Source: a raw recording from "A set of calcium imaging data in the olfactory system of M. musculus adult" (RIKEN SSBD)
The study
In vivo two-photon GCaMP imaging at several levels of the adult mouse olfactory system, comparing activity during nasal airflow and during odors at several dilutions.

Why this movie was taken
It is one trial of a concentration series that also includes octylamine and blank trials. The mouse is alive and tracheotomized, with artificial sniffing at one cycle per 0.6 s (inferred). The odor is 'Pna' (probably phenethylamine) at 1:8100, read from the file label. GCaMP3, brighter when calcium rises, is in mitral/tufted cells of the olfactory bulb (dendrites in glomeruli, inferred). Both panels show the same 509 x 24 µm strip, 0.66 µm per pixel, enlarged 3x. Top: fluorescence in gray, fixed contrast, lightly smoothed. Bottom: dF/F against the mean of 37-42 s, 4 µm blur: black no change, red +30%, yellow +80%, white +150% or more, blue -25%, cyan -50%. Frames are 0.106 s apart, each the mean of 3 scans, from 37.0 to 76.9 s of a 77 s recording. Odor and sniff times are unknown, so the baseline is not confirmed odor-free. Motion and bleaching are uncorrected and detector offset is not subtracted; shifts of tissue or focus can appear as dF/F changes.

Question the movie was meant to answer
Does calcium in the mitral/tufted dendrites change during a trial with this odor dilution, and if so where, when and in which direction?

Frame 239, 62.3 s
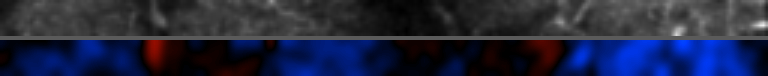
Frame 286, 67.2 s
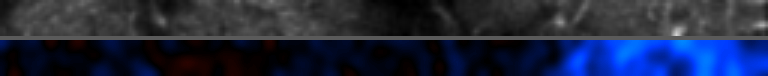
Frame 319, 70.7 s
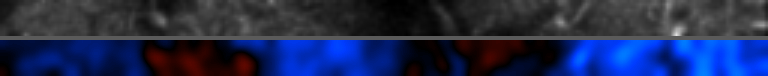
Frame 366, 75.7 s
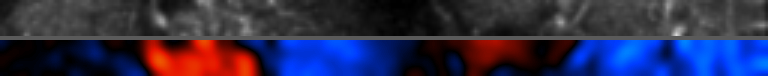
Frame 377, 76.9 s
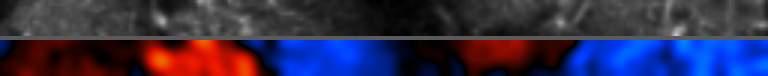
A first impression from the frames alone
A glomerulus that hardly answers the odor becomes steadily active when the sniff rhythm stops. Seen: from about 71 s this half rises to about 35% by 73.2 s and stays 18-35% up without a 0.6 s rhythm, while the abutting half is 20-22% low. The boundary is sharp and fibres keep their positions. Earlier notes say a blank trial does this more weakly and later. Established: glomeruli interact through periglomerular and other inhibitory circuits. Inference: airflow-driven glomeruli may hold this one down, so still air releases it. Intrinsic bursting, a chemical stimulus in still air or a change in animal state are alternatives. The larger rise after odor may mean that odor history strengthens the release, but only one trial of each was compared.

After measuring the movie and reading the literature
One smell-circuit patch brightens when artificial sniffing stops
When artificial sniffing seemed to stop in one mouse, one smell-processing patch dimmed in all five recordings, while the patch touching it slowly brightened in four of them, including one without odor.

The mouse breathed through its trachea while an artificial sniff drew air through the nose every 0.6 s. No airflow record came with the files. The 1.67 Hz rhythm in the sniff-locked half of the middle patch ends near 70.3 s in all five movies, which I take as the end of sniffing (inference). A trial without a stop, sensory axon imaging and block of inhibition could not be tested, so the cause is open.

In this movie the sniff-locked half falls from +8% to -38%, and the half touching it climbs from +8% to +50%, about a second later. In the first 18 s the same comparison stays within 1.5%. The rise is present in 95% of the source pixels and in the raw gray level, and lateral shift is tiny. Averaging, blur and baseline choice cannot produce opposite one-way changes across a border. Focus is not fully excluded: edge contrast beside the second glomerulus falls by 3-16% in four movies, though that edge includes brightening tissue.

Counts: the falling half falls in 5 of 5 movies, the second dim glomerulus rises in 5 of 5, and the named half rises in 4 of 5, including the blank. In octylamine 1:300 the named half had already reached +92% during continued sniffing, so it is neither unresponsive nor always held down.

The first reader's observation is confirmed, with a larger size. The interpretation is only partly supported. Release from airflow-driven inhibition fits the order in time and the opposite signs, but several measurements go against a simple version. The named half itself follows the sniff by 3-6%, as much as the left glomerulus, which ends slightly up, and the right patch falls clearly at the stop in only two movies. Sensory axons that fire more in still air would give the same picture. Odor history is not a general strengthener: the fibre rises most in the blank, and there is a single blank.

The record names no paper; the probable source, Iwata et al. 2017, was not readable. The nearest opened work shows that fast sniffing without odor depolarises some mitral/tufted cells and hyperpolarises others (PMC6030445), and that stopping airflow silences driven cells (PMC3027679). What remains new is narrow: in one strip of one mouse, particular glomeruli slowly brighten after an airflow stop. Repeated odor-free stops with axon imaging would decide between release and direct input.

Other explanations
(1) Receptor-level: the sensory axons of midL and G2 are themselves quieted by moving air or fire more in still air (25%). For: same glomeruli in each trial. Against: midL's rhythm shows it gets some sniff-timed drive. Needs axon imaging; not run. 
(2) Residual or new chemical stimulus in still air, or a flow-line change at trial end (15%). For: midL answers octylamine late with a fine pattern like the stop rise (r = 0.88). Against: present in the labelled blank (4 of 5 overall). 
(3) Intrinsic external tufted cell activity, or return to a pre-sniff level (10%; overlaps with release). The movies begin with sniffing already on. 
(4) Focus or tissue shift, or scaling (3%). Against: lateral shift from 66-70 to 74-77 s is at most about 0.25 µm in any of five movies, opposite adjacent signs, slow ramp. For: gradient contrast at the edge of G2 falls after the stop by 3% (main), 16% (blank), 11% (Oca2700) and 9% (Pna900) and is unchanged in Oca300; at columns 140-156 it falls 7% in the blank and changes by up to 2% elsewhere. This edge includes the brightening glomerulus, so it is not an independent focus marker. 
(5) Change of animal state (2%): would have to fall at 70.3 s in five of five.

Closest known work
Nearest opened: PMC6030445 (Jordan 2018; passages). In awake mice without applied odor, fast sniffing depolarised 7 and hyperpolarised 9 of 26 mitral/tufted cells. Same: sniffing alone shifts baseline in both directions. Differs: single-cell voltage, faster sniffing rather than a stop. 
PMC3027679 (Courtiol 2011; passages): odorless flow on vs off in rats; 33 of 45 cells insensitive, 12 air-sensitive, 75% of these silent with flow off. Same: controlled flow, driven units silent without it. Differs: spikes; no rise in still air in the passages read. 
PMC6597857 (Short and Wachowiak 2019; passages): clean-air inhalation suppressed 21 of 231 superficial tufted and 2 of 89 mitral cells, phasically. Differs: no stop. 
PMC13116878 (2026; passages): plugging a nostril lowers basal glomerular activity overall after 40-80 min; opposite group direction, far slower. 
PMC7378796 (passages): sniff-locking, no stop in the passages read. PMC12506969 (passages): airflow engages bulbar inhibition. PMC6367436 (search opening only): lateral inhibition from a handful of glomeruli. 
Left as new, as far as searched: the same two or so glomeruli slowly brightening within about 0.5-2.5 s of an airflow stop beside one that dims.

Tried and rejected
Odor-history strengthening as a general effect: not supported. 'All sniff-locked patches dim and all unlocked ones brighten': rejected; the left and right patches do not fit and midL is itself modulated. Whole-patch noise: excluded by null contrasts and split-half covariance. Repeated frames or saturation: excluded. Motion: under about 0.25 µm; focus not independently testable, and the gradient check is mixed. 'Unresponsive glomerulus': rejected by Oca300. Oca300 as a plain replicate: rejected; its change map correlates only 0.53-0.67 with the others and its midL fine pattern after the stop 0.35 with the main movie. Processing: averaging 3 scans gives 9.4 Hz, which cannot turn a 1.67 Hz rhythm into a one-way rise; blur is far narrower than the patches; the rise is also in the raw gray level, 42 to 59. Offset not subtracted alters percentages, not signs. The two-dimensional slice cannot exclude out-of-focus light. Searches were exhausted at a check.

